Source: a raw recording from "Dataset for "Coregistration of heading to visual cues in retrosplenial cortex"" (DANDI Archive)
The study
The authors image calcium activity in posterior dysgranular retrosplenial cortex of awake, head-fixed mice in a round, air-floated chamber with visual cues on its wall, to study how this cortex relates the sense of heading to visual landmarks. Across the collection, heading relative to the wall is changed by a motor, by the mouse's paws or by turning the mouse; local neurons or incoming axons are imaged.

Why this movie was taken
It is one of many recordings and was not chosen for what it shows. A motor turns wall and floor around female mouse SKKS089 (first rotation block, stated to be lit by protocol). Excitatory neurons express GCaMP6s (Slc17a7-Cre); brightening reports calcium rises from firing. Single two-photon fluorescence panel, 1.63 µm per pixel, about 780 µm across; orientation may be rotated or mirrored. 150 frames, 0.4 s apart, 0-59.6 s, each averaging 4 raw frames. Heading starts at 87 degrees and increases steadily; full turns end at 18.9, 37.6 and 56.3 s. Cue positions were not recorded. Sideways motion was corrected, but focus shifts remain; slight smoothing, fixed contrast, no bleaching correction. The clip is an excerpt (raw frames 237-836 of 7550).

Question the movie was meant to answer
Does the activity of individual neurons relate to heading relative to the chamber, and if so, how?

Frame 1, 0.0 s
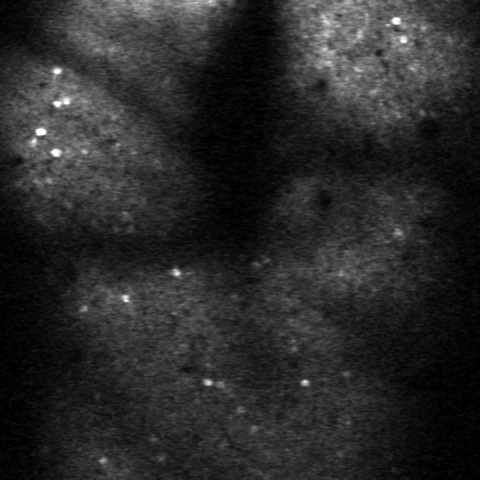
Excitatory neurons of the posterior dysgranular retrosplenial cortex are being watched here in an awake mouse. From other work, this region receives visual input and head-direction signals from the thalamus, and some of its cells probably help anchor the sense of heading to landmarks. Because the head is fixed, the motor turns the world around the mouse: the landmarks sweep past while the vestibular organs report no head rotation. A neuron tied to heading relative to the chamber should therefore brighten at the same heading on each turn of roughly 19 s. GCaMP6s calcium signals outlast spikes by a second or more, so each response will be smeared over tens of degrees and lag the firing.

At 87 degrees, activity looks sparse. Around twenty compact, soma-sized spots stand out, the brightest clustered in one patch of tissue at one side, while most neurons merge into the dim haze of neuropil, the mesh of dendrites and axons. The broad dark bands are probably surface blood vessels that absorb light above the plane, so silence there cannot be judged. One frame also cannot separate cells firing now from cells with high resting calcium or heavy GCaMP6s expression; only changes over time will.

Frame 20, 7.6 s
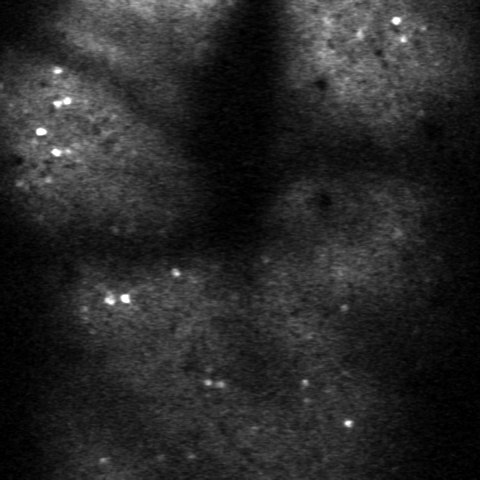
Different neurons become active as the chamber turns from 87 to about 232 degrees. A soma in the tissue farthest from the brightest cluster emerges by 1.2 s (about 110 degrees) and is still bright at 7.6 s. Another appears around 4.0 s (about 164 degrees), right beside a neuron that had itself brightened earlier, and both stay lit. GCaMP6s decays in a second or two, so glows this long probably need repeated firing rather than one burst. A weaker cell below the dark vessel band peaks near 2.4 s and has faded by 7.6 s.

The whole field also rises and falls together: neuropil in every patch brightens by 12-24% to 2.4 s, drops by 14-27% at 3.2-3.6 s and recovers by 4.4 s. Cells in the brightest cluster and the far soma dip with it. A shared drive such as arousal, or movement of the brain, fits this better than separate heading responses. The newly lit neurons outlast it. The cluster otherwise holds much of its brightness across 145 degrees, so high resting signal or sustained firing fits it better than narrow tuning.

Passing landmarks could drive the new responses, but so could arousal or movement. The test is whether these cells fall silent and return at the same headings, near 20 and 23 s.

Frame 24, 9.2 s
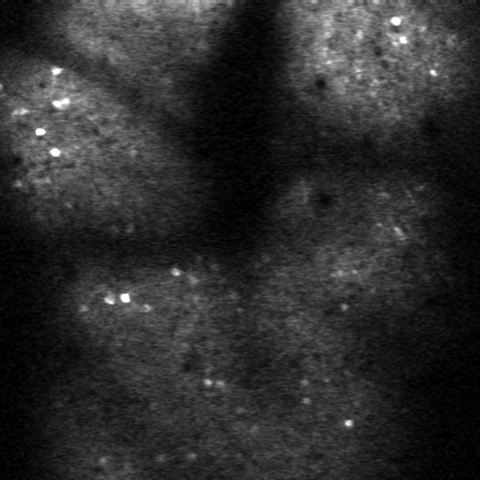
Activity or focus, and possibly both, changes in several patches of tissue at once as heading passes from 232 to about 262 degrees. In the patch across the vessel from the brightest cluster, the neuropil turns grainier from 8.8 s and a soma-sized spot lights up near its outer edge, strongest at 9.2 s. In the dim tissue just below, an elongated, process-like streak strengthens over the same frames, perhaps a dendrite filling with calcium. A ring-like soma also appears beside the previously lit pair, while one member of that pair dims and its partner stays bright.

Such synchrony could mean a shared drive, such as a landmark, arousal or movement. But fine processes and new spots emerging together while other faint ones fade also fit a small focus shift, so these are weak candidates for heading tuning until they return near 27.5-28 s.

The far soma lit since 1.2 s remains bright, now across roughly 150 degrees, which argues against a narrow heading response.

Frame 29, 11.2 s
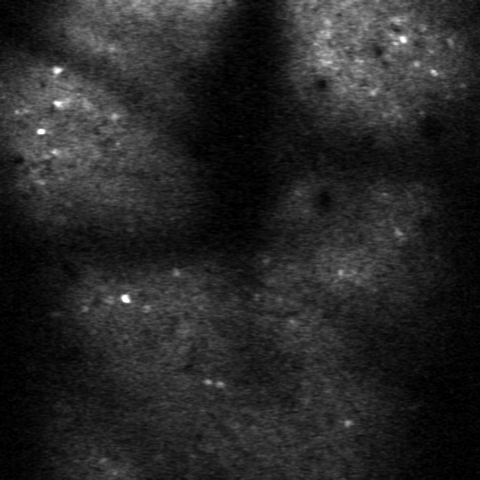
The imaged plane probably shifts in depth from about 10 s (heading about 280 degrees), so this interval says little about heading coding. Neuropil dims in every patch and its fine pattern also changes, as expected when a different layer enters the plane. The lower neuron of the brightest cluster fades sharply between 10.0 and 10.4 s and keeps fading to 11.2 s, the pair's second member falls over 9.6-10.4 s, and the faint somata farthest from the cluster are lost. Meanwhile other spots emerge in both upper patches. The far soma lit since 1.2 s halves in brightness, but its dimming overlaps the shift and cannot be called the end of a heading response.

Some neurons hold through this change. The soma that lit up at the outer edge of the patch across the vessel stays bright to 10.0 s and then declines gradually, still visible at 11.2 s, as calcium clearing after a burst would look. The ring-like soma also stays lit to 10.8 s before dimming, and the pair's first member does not dim at all. Such persistence favours real calcium in these cells. A similar change near 29 s would favour heading.

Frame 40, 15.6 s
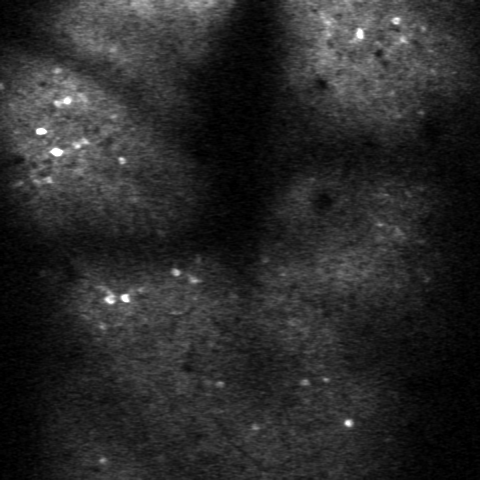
Much of the field recovers together as heading goes from about 301 degrees through 0 to 25 degrees, with firing in several neurons added on top. Neuropil is dimmest at 12.0 s and regains 15-24% in every patch by 14.4 s. Cells lost near 10-11 s, including the cluster's lower neuron and a soma at the top of the patch across the vessel, return mostly over 13.6-14.4 s. A plane moving back to its earlier depth would explain this, although shared input could contribute.

Part of the change is too gradual for refocusing alone. Beside the pair's persistently bright member, its dimmed partner climbs from 13.6 to 15.6 s. A soma on the inner side of the patch across the vessel strengthens from 14.0 s, and a new soma appears near the brightest cluster by 14.8 s. The cluster's lower neuron keeps growing brighter after its jump at 14.0 s. Such build-up suggests successive spikes adding calcium faster than it is cleared.

The far soma re-brightens from 12.4-12.8 s after its dip. Having been bright over much of the turn, it looks broadly active rather than narrowly tuned. Heading coding predicts returns of these cells near 32-34 s.

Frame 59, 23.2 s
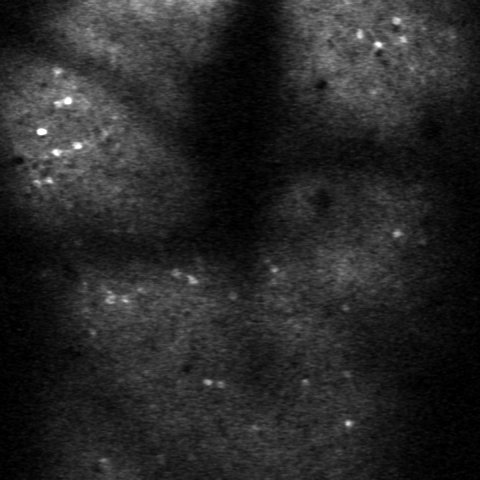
The second turn now tests heading coding, and the results are mixed to poor as heading runs from 25 through 87 to about 170 degrees. In the pair near the vessel, the persistently bright member fades over 17.6-19.2 s. The second member, which appeared around 164 degrees on the first turn, stays bright to 20.8 s, falls by 22.0 s and is still dim at 23.2 s. The staggered fading suggests separate declines in firing. The far soma is weakest near 22.0 s, close to 149 degrees, and recovers by 23.2 s. It also dipped near that heading on the first turn, but both dips came when neuropil dimmed across the whole field (by 13-16% this time), so a shared influence explains them as well as heading does.

Other neurons take over. Across the vessel, a soma that could not be seen at 14-15 s climbs steeply to 17.2 s and stays bright. In the brightest cluster, the lower neuron weakens after 20.8 s as its close neighbour holds. Well below the vessel, one member of a close pair jumps by 18.0 s beside a fainter one, a second cell is lit over about 19-22 s, and another emerges by 21.6-22.0 s in the tissue across the midfield. These opposing changes suggest shifting ensembles, perhaps driven partly by arousal or movement. Returns near 37 and 41 s would support heading for the newcomers.

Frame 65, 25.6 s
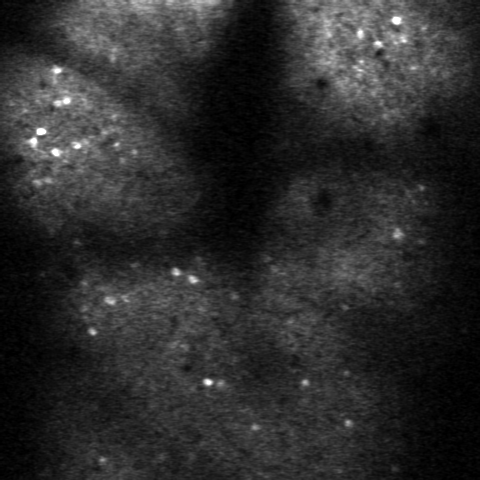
The whole imaged field brightens as heading passes from 170 to about 216 degrees, on top of some real firing. Between 24.0 and 25.6 s neuropil gains about a quarter in the patch across the vessel, where it turns grainy, and 5-10% elsewhere. Shared input linked to arousal or movement could do this, as could motion of the brain. Beside the brightest cluster soma, a neuron that was dark at 24.8 s reaches full brightness in two frames, as a burst would produce. It was also lit at 0-2.4 s, at quite different headings. The cluster's lowest soma and the far soma fade over 24.4-25.6 s against the trend, so a small focus change may be mixed in.

A similar grainy texture appeared at about 255-262 degrees on the first turn. It now begins near 200 degrees, roughly 2.5-3 s before the heading-based prediction, which weakens a heading explanation.

A soma at the side of the tissue below the vessel climbs steadily from about 22.8 s, before the broad change, and is brighter still at 25.6 s, so it is a good firing candidate. In the pair near the vessel, the second member recovers at 23.6 s, slightly late for a return at 164 degrees, while the first stays dim. A return of the side soma near 43 s would support heading tuning.

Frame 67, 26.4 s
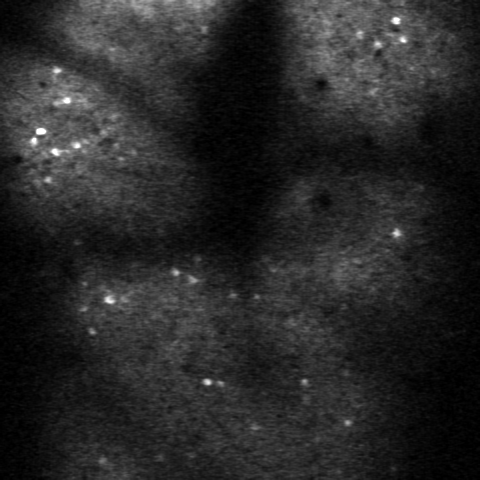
The shared brightening is already ending as heading passes from 216 to about 231 degrees. Neuropil falls back by 18% in the patch across the vessel and 8-9% elsewhere over 26.0-26.4 s. Within that patch one soma dims while a neighbour near the outer edge brightens by 26.0 s and holds. Near the brightest cluster, one small soma fades and a lower one reappears. Such swaps fit a slight refocusing, though calcium could also decay after a short burst of input.

Some neurons hold real calcium through the change. The soma beside the brightest cluster that flared at 25.6 s stays almost as bright, as GCaMP6s would after a burst while neuropil dims around it. In the dim tissue below the patch across the vessel, a soma goes from diffuse to compact and peaks at 26.0 s, staying bright.

In the pair near the vessel, the first member is now faint. The second dips at 26.0 s and jumps back at 26.4 s, near the heading where it was also bright on the first turn. That is a match, but this cell has been bright at many headings. Two other somata at the edge of the vessel dim.

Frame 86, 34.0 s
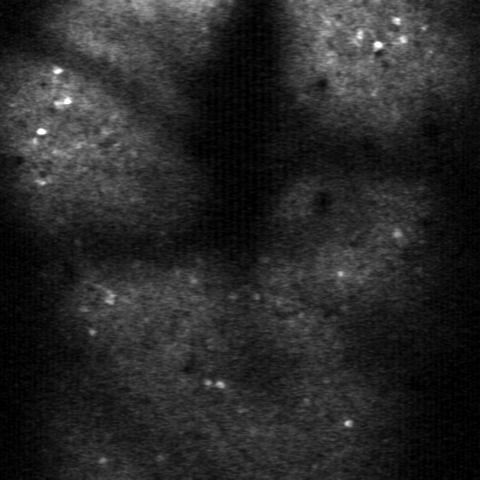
Most heading predictions fail or are met only loosely as the chamber turns from about 231 to 18 degrees. Neuropil brightens by 10-21% in every patch at 28.8 s, about a second after the time predicted from the first turn. Because such field-wide rises recur every few seconds, a near match is easily chance. The ring-like soma and the outer-edge soma do not return. In the pair near the vessel, which was bright on both sides at 15.6 s, the first member is nearly gone; the second is bright at 28.0-31.2 s but dim at 34.0 s. The far soma is bright from 28.8 s through headings where it dipped before, again suggesting broad activity.

Across the vessel, two neighbouring somata brighten together by 34.0 s. The brighter one was not visible at 14.0 s, so it is not a return. The one on the patch's inner side, which did rise from 14.0 s, climbs from nearly lost at 30.0 s to moderate brightness. It has returned roughly on schedule and remains a candidate, though one repeat could be chance.

The side soma below the vessel is bright at 28.4-32.8 s and then fades, consistent with a firing bout. Beside the brightest cluster soma, the neuron that flared at 25.6 s decays over several seconds and flares again at 32.8 s, at a different heading. The late dimming of the cluster's lower neuron is ambiguous.

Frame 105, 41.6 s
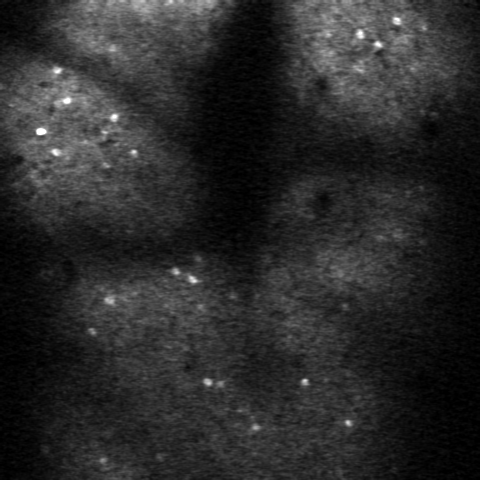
Active neurons are being swapped, partly in step with shared swings, as heading goes from 18 through 87 to about 164 degrees. Neuropil rises across the whole field to 36.8 s and again from 40.4 to 42 s, and somata in several patches sharpen near 36.4 and 41.6 s. A close pair well below the vessel brightens at 36.4-36.8 s, near 64-72 degrees, as it did near 73 degrees on the second turn. That fits the prediction, but the left cell has also jumped with other field-wide rises at unrelated headings, so shared drive explains it as well. The midfield soma predicted near 41 s does not return.

In the pair near the vessel, only the second member is left. It peaks at 36.0 s, is bright again at 39.2-39.6 s and is fading through 164 degrees, where it first appeared, so it fails there. Two different somata at the edge of the vessel brighten at 41.6 s.

In the brightest cluster's patch, one low soma peaks at 39.2 s and is lost by 41.6 s, while another, nearer the vessel, emerges strongly only at 41.6 s. A third, farther out, stays lit from 39.2 s through the general dimming at 40.4 s, favouring sustained calcium.

Across the vessel, the inner-side candidate is brightest at 36.0-36.8 s, then weaker. Two somata in the dim tissue below it vanish after 37.6 s. The far soma remains lit, again suggesting broad activity.

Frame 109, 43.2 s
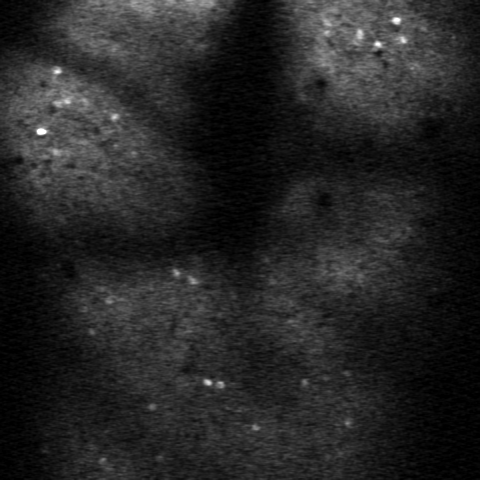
The whole field dims again as heading goes from 164 to about 195 degrees, while some neurons show more sustained calcium changes. Neuropil peaks at about 42.0 s and has lost 12-15% in every patch by 43.2 s. An inner soma of the brightest cluster's patch fades progressively after 42.0 s, the cluster's lower neuron dims, and the far soma halves. Shared drive or falling focus fits such joint dimming better than separate heading responses.

Some neurons go their own way. Across the vessel, a soma appears by 42.0 s and stays lit to 43.2 s, while another nearby grows brighter. Well below the vessel, both members of a close pair brighten by 42.0-42.4 s and stay lit, and a new soma emerges beside them at 42.4 s and holds through the dimming, which favours real firing.

The side soma below the vessel, predicted to return near 43 s, instead dims from 41.6 s. Because the field is dimming too, this counts only weakly against its heading tuning. In the pair near the vessel, the second member fades to a faint spot, joining its partner. The two somata at the vessel's edge weaken as well.

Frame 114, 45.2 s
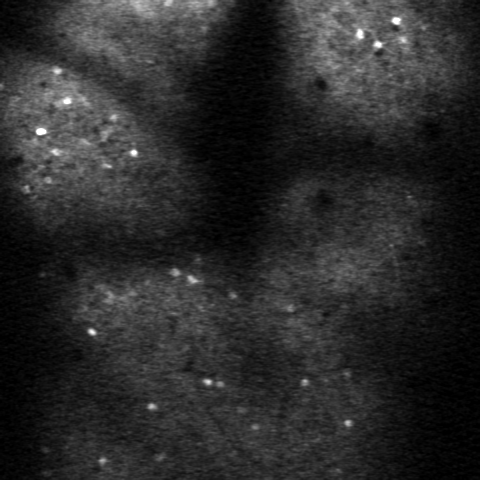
Several excitatory neurons are probably adding calcium as heading goes from about 195 to 233 degrees. The side soma below the vessel strengthens from 44.0 s to a bright, compact spot at 45.2 s. Its return comes about a second after the predicted 43 s, near the headings where it rose on the second turn. That makes it a weak heading candidate, since there was no matching rise on the first turn.

Two new bouts begin below the vessel. The soma that emerged at 42.4 s, beside the close pair, doubles in brightness between 44.4 and 45.2 s, and a soma in the tissue below the midfield, dark until now, climbs from 44.0 s. Such steady build-up fits repeated spiking. In the brightest cluster's patch, a faint soma near the inner edge jumps between 44.4 and 45.2 s and stays bright, as a burst of spikes would produce. However, the far soma sharpens around the same time, so a shared drive such as arousal, or refocusing, could contribute.

In the pair well below the vessel, the fainter member dims while its partner stays bright, so its brightening was short-lived.

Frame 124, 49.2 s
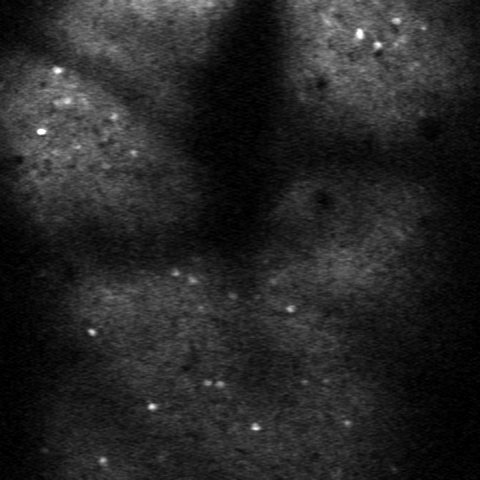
Several excitatory neurons finish or start firing bouts as heading goes from about 233 to 310 degrees. The soma at the inner edge of the brightest cluster's patch, which jumped at 44.8 s, stays lit with dips until 47.6 s and then fades to a faint spot by 49.2 s, as expected when spiking stops and calcium clears. Nearby, the close neighbour of the cluster's lower neuron, last bright on the second turn, flares within two frames at 45.6-46.0 s and decays over the next few seconds. The fast rise and slow fall favour a burst, although a neighbour and the lowest somata dim as it appears.

Below the vessel, three bouts build. The soma beside the close pair is bright by 45.6 s, stronger by 46.8 s and stays so. A second, in the tissue below the midfield, climbs to a peak at 48.4 s. A third climbs from 46.4 s to become bright by 49.2 s. These staggered rises fit accumulating spikes. Meanwhile the close pair's long-bright member fades and the far soma weakens.

Across the vessel, two somata dim at 46.0-46.4 s, then recover over 46.8-47.2 s with sharper surrounding neuropil, probably partly refocusing or shared input; the outermost soma dims later, which leaves room for firing. Returns of the risers on a further turn would test heading tuning, but lie beyond this excerpt.

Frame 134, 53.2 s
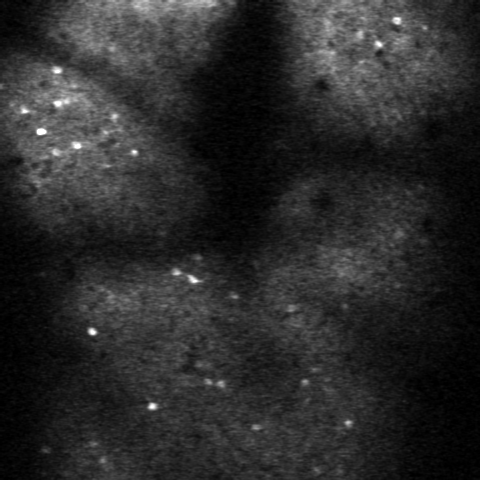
Several excitatory neurons start or end firing bouts as heading goes from about 310 through 0 to 27 degrees, before another field-wide brightening. In the brightest cluster's patch, an inner soma, the lower neuron's close neighbour, emerges again by 50.8 s and is brighter by 52.0 s, favouring repeated spiking. Several neighbours then sharpen together between 52.4 and 53.2 s, along with cells elsewhere and neuropil in every patch, so shared input such as arousal, or refocusing, fits better than separate heading responses.

Across the vessel, the inner-side candidate fades through 49.6-51.2 s and stays dim to 53.2 s, although it brightened around these headings on the first two turns. It therefore fails on the third. A different soma at the top of the patch brightens by 50.4 s and holds.

Well below the vessel, a bright soma declines after 51.2 s, ending the bout that had built by 49.2 s. The far soma brightens by 50.4-50.8 s. The pair near the vessel, bright at this heading on turn one, is now lost; the bright spot near it at 53.2 s is a separate soma at the vessel's edge. The side soma remains lit about 150 degrees after 45.2 s, which argues against narrow tuning.

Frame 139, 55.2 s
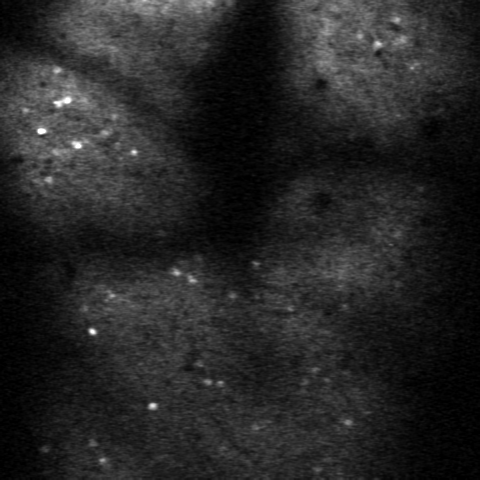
Single-cell firing changes overlap with a general dimming as heading goes from about 27 to 66 degrees. Neuropil falls by 9-13% in every patch between 53.2 and 55.2 s. Against that fall, in the brightest cluster's patch, one member of two touching somata climbs from 53.6 s, overtaking its neighbour by 54.8 s and staying bright. This gradual rise favours accumulating calcium. A low soma appears between 54.0 and 54.4 s and then holds, which fits a burst followed by continued firing, although several somata around the patch edge fade at about the same time and a slight movement of the plane cannot be excluded.

Across the vessel, the top soma dims over 54.0-55.2 s while an inner neighbour recovers until 54.8 s. The inner-side candidate stays dim at headings where it had been bright on both earlier turns, so it is no longer a convincing heading cell.

The soma at the vessel's edge that peaked at 53.2 s weakens at 53.6 s, so its brightness was brief. The far soma is also dimmer than at 52 s. The side soma remains lit, now across roughly 190 degrees, further weakening narrow tuning.

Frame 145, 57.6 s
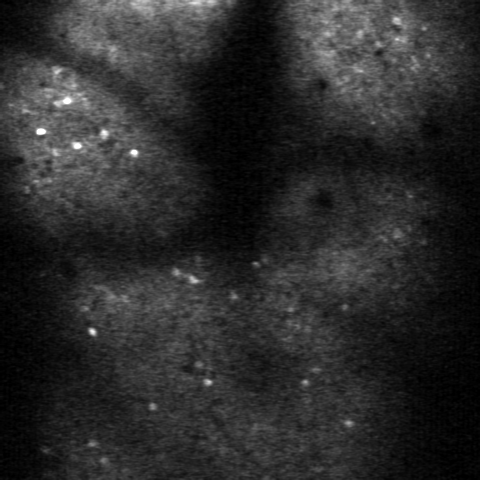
Several excitatory neurons are probably adding calcium as heading goes from about 66 through 87 to 112 degrees, before the whole field brightens again. In the brightest cluster's patch, an inner soma climbs from faint at 55.2 s to bright by 56.4 s and holds. The soma nearer the vessel strengthens through 56.4-57.2 s. These staggered, lasting rises while neighbouring bright somata stay steady favour repeated spiking. The weaker of the two touching somata fades, as does a low soma, so firing is not rising throughout the patch.

Well below the vessel, a bright soma dims progressively over 55.2-57.2 s, consistent with a bout ending.

Across the vessel, an inner soma falls by 56.4 s. From 57.2 s neuropil brightens in every patch, most in that one, where it turns grainy. In the same step one member of the close pair below the vessel jumps from almost dark to bright while its partner stays dark. This cell has repeatedly brightened with field-wide rises, here some 40 degrees from its earlier matches, which favours a shared drive over heading. The side soma remains lit across nearly 240 degrees, so it looks broadly active.

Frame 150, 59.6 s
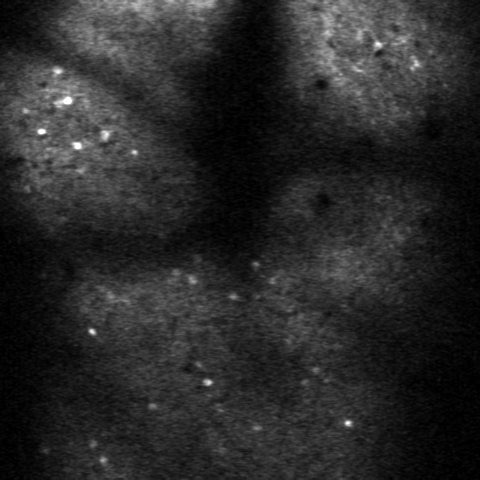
Some neurons end firing bouts while others gain calcium as heading goes from about 112 to 150 degrees. In the brightest cluster's patch, the soma nearer the vessel, which had strengthened just before, fades to a small spot while close neighbours stay bright, as expected when spiking stops and calcium clears. An inner soma dims by 58.4 s and rebounds at 59.2 s, as one across the vessel reappears abruptly, so that rebound may be refocusing or shared input.

The far soma brightens from 58.8 s, unlike its dip near 149 degrees on the second turn. The pair near the vessel stays dark; both cells were lost earlier, and the spots fading there are two other somata at the vessel's edge. The side soma stays lit across about 275 degrees, fitting broad activity.

Over roughly 3.2 turns, no neuron repeats convincingly at one heading. When the three complete turns are compared cell by cell, about as many of the 65 brightest somata repeat as chance would give (three to five, against three expected). Shifting bouts, broad activity and field-wide swings dominate; weaker tuning would need averaging over many turns.

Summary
Excitatory neurons of dysgranular retrosplenial cortex probably combine visual landmark, head-direction and arousal signals. With the head fixed, the motor turned the landmarks around the mouse for about 3.2 turns. Activity was sparse, a few dozen bright somata over dim neuropil, and the active set kept changing. A far soma below the vessel lit by 1.2 s and stayed bright for much of the clip. In the pair near the vessel, one cell faded for good over 17.6-28 s and the other, after several bright spells, by about 44 s. A side soma, dark at first, rose over 22.8-25.6 s, again over 43.6-45.2 s, and stayed lit to the end. Bouts built up or faded over seconds in several cells, for example from 44 to 49 s and from 55.2 to 57.6 s, as expected when spikes add calcium and GCaMP6s then clears. On top of this, neuropil in every patch brightened and dimmed together, typically by 10-25%, every few seconds, and many somata followed. At 10-14 s the fine pattern of the neuropil changed too, so that episode was probably a depth shift. The pattern also drifted slowly over the minute, so gradual losses and gains of cells may partly be drift.

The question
The movie answers this only partly, and gives no convincing sign of heading tuning. Among the 65 brightest somata, three to five repeated their pattern over three turns better than chance at the 5% level, where three would be expected. A strong, narrow heading response would have been caught in most cells; a weak one would mostly have been missed. The best single candidates fail: the inner-side soma across the vessel rose near 0 degrees on the first two turns but was dim there on the third, and the close pair below the vessel matched at about 70 degrees twice, yet one of its cells also brightened with field-wide rises at other headings. The far and side somata span most headings. Other recordings do find head-direction cells here (PMC10932540), so so few turns, depth changes and shared swings leave weak or variable tuning possible.

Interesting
1. The field-wide swings came at different headings on different turns, so they do not follow the landmarks simply. Arousal-linked input spreads widely over dorsal cortex (PMC10238096) and could cause them, but so could movement of the brain; low to moderate confidence. Pupil and paw tracking with volumetric imaging, or a structural red label, would separate these.

2. Close neighbours are not locked together. In the pair well below the vessel, one member dominates at 0.0 s, the other at 15.6 s, both are lit at 34.0 and 49.2 s, and the first stands nearly alone at 59.6 s. They may receive different inputs, or lie at different depths; low to moderate confidence. Trial-averaged correlations would test shared input.

3. One cluster soma is bright in every frame, through all the swings and the depth shift. It could fire tonically, or be overfilled with GCaMP6s and in poor health; its display is saturated, so I cannot tell. Nuclear filling in a depth stack, response kinetics, or targeted electrical recording would decide.

